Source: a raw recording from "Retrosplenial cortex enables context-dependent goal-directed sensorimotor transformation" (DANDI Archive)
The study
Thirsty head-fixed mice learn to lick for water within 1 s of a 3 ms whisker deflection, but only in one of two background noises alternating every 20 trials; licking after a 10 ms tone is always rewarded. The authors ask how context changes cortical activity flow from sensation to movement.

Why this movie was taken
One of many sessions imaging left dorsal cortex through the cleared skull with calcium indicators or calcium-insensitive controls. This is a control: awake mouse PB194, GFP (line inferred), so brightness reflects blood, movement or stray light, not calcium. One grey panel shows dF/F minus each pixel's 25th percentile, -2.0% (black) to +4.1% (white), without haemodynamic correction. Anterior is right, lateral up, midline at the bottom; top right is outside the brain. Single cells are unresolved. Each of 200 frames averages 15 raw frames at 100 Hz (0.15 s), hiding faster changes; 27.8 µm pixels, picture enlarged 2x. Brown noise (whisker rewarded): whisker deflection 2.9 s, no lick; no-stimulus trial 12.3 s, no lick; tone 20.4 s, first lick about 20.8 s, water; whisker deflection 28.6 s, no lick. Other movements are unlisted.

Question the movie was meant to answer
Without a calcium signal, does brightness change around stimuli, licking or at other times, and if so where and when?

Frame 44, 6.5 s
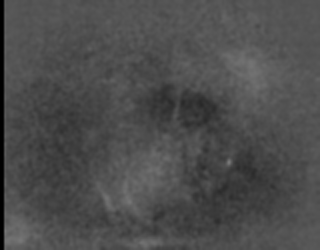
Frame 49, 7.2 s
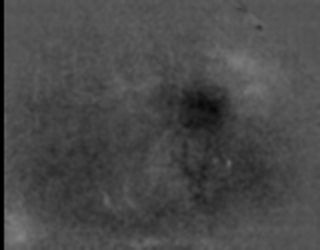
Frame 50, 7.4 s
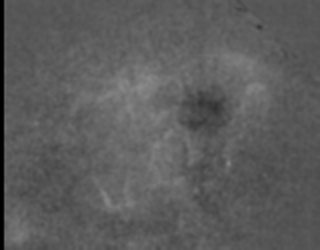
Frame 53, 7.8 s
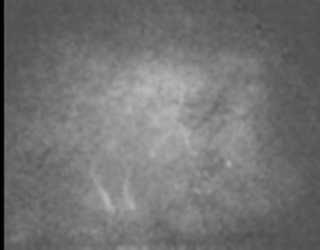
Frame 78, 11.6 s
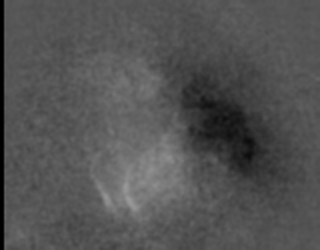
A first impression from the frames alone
The medial island spared by spontaneous dimming is the same territory that dims most after licking. Frames: at 6.5-6.8, 11.6, 12.8, 16.2 and 17.0 s an oval of medial cortex stays brighter than the surrounding or neighbouring dimmed cortex. At 23.9-26.7 s a dark patch of nearly the same outline and position goes to or below the display floor while lateral and anterior cortex stay near or above reference. The notes treat sparing and post-lick dimming separately. Inference: this may be one vascular or functional unit, quiet during orofacial or face-linked blood surges and recruited by whole-body or limb movement. A different baseline state, venous pressure or displacement could also contribute.

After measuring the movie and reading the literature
Spared cortical island is a baseline illusion
A patch of mouse cortex that seems to stay bright while its surroundings darken is mostly an illusion: the patch darkens strongly after a later bout of licking and movement, which lowers its per-pixel zero line for the whole clip, and its earlier dips are about as deep as its neighbours'.

Stated first: the tests needed to name the cause of the post-lick darkening (reflectance, limb video, registration of raw images) could not be run, so its cause is inferred. The tests of the claimed sparing could be run, and most, not all, go against it.

This GFP mouse reports no calcium, so darkening most likely means more absorbing blood, or movement. The first reader saw a medial oval exempt from several spontaneous dimmings that then darkens most after the lick, and proposed one vascular or functional unit.

As displayed, this is right: the oval is brighter than its ring in 5 of 5 dips, with a close outline match in 3 of 5. The dark patch is also there: -2.05% against -0.46% in its ring at 26.2-26.9 s, unclipped and with fine vessel relief inside it back to pre-lick level.

The sparing is mostly made by the display. The movie subtracts each pixel's own 25th percentile over the clip. Pixels dark for seconds after the lick get a lower zero and look raised at other times. The oval exceeds its ring in 136 of 136 pre-lick frames, by almost as much outside dips (0.41%) as inside them (0.49%), and the pre-lick offset map is the inverse of the dark patch (r -0.94). Against the frames just before each dip, 4 of 5 dips are as deep in the oval as in its ring or within 0.1% of it; 16.2 s is shallower (-0.67 vs -0.96%), though posterior cortex dims less still (-0.44%). Across four GFP movies, each with its own patch, 19 of 21 quiet dips are displayed as spared, yet the median patch/ring depth ratio is 1.00; 4 of 21 are at or below 0.80, none of the 8 in this movie. The measure can see sparing: halving the oval's fast signal lowers its gain from 1.19 to 0.65. Fake late dark patches produced apparent sparing at 3 of 3 other sites.

Evidence the other way: overlap at 16.2 s stays above chance after re-baselining (Dice 0.59), and the oval brightens slowly relative to its ring before the lick, so the baseline effect is not the whole offset.

What remains is medial darkening after movement, in 3 of 3 other GFP movies and 7 of 7 windows picked by eye, 2 of them without a listed lick. Blood-volume increase in limb cortex after movement is already described (PMC8802326), as are behaviour-linked GFP changes from blood (PMC12119086). The source paper uses a session-wide F0 and, for its aligned images, pre-stimulus subtraction, so this artefact belongs to the movie, not to those averages. Claims extend only to these four GFP clips from three mice.

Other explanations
1) One unit truly quiet in spontaneous dips, recruited after movement. For: displayed outline; 16.2 s residue; 4 of 21 automatic dips. Against: median ratio 1.00, 0 of 8 in the main movie, and injected sparing is readily detected. About 0.05.
2) Slow real rise of island brightness in stillness before the lick. For: island-ring difference drifts from about 0.3 to 0.6-0.7. Against: smaller than the baseline effect and not tied to dips. About 0.05 as main cause; may contribute.
3) Displacement or focus causes the dark patch. For: fine relief outside the island rises to 0.166-0.169 at 21-25 s (0.097-0.110 before), a bright midline, no motion correction. Against: at 26.2-27 s relief in the island is 0.122 (0.122-0.131 before) while island-ring is still -0.97; outside relief stays slightly raised at 0.117, and the midline is still bright at 1.4%. About 0.15.
4) Venous pressure or a global blood shift. Ring dims too in 6 of 7 windows elsewhere. Not separable without reflectance; about 0.15.
Lag: midline leads island darkening by 1.8-2.6 s in 4 of 4 movies, but r is only -0.33 in PB193 and in the main movie zero lag is nearly as good (-0.64 vs -0.75), so it is weak evidence. (Rivals 1-2 concern the sparing, 3-4 the dark patch.)

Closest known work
Nearest: PMC8802326 (opened, passages). Review of awake neurovascular imaging; a figure caption separates locomotion-evoked blood-volume responses in forelimb/hindlimb cortex from frontal cortex, and the text says walking and brief twitches give robust vasodilation in somatosensory cortex. Same: movement followed by a blood signal in limb cortex. Differs: reflectance and locomotion, not GFP after licking.
PMC12119086 (opened, passages): widefield and two-photon GFP changes from haemodynamic occlusion, spatially heterogeneous and linked to behaviour. Differs: V1 and ACC, no limb patch, no baseline artefact.
PMC8032960 (opened, passages): choice of F0 changes calcium event measures. Same family of baseline problem; cellular, no spatial inversion.
PMC13313688 (opened, passages): source; no such patch in passages read.
PMC9010417, PMC11931294 (abstracts only): locomotion and cortical haemodynamics.
Left as new: nothing biological; only a worked example of a percentile baseline imprinting the negative of a late event on earlier frames.

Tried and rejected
Differencing with 3, 6, 10 and 15 reference frames: only 16.2 s is clearly shallower in the island. Median instead of 25th-percentile pre-lick baseline: overlap gone at 3 of 5 dips, near chance at 11.6 s (0.17), still 0.46 at 16.2 s. Dropping only frames 141-190 does not equalise the percentile (0.63 vs 0.22): frames 191-200 remain and the pre-lick drift contributes. Other-movie dip test run after the first draft: 21 quiet dips, depending on a midline criterion that kept only 19-29% of frames in the other movies. Not possible: raw-image registration, limb/jaw video, isosbestic reflectance. GCaMP movies not used as tests because calcium confounds them.

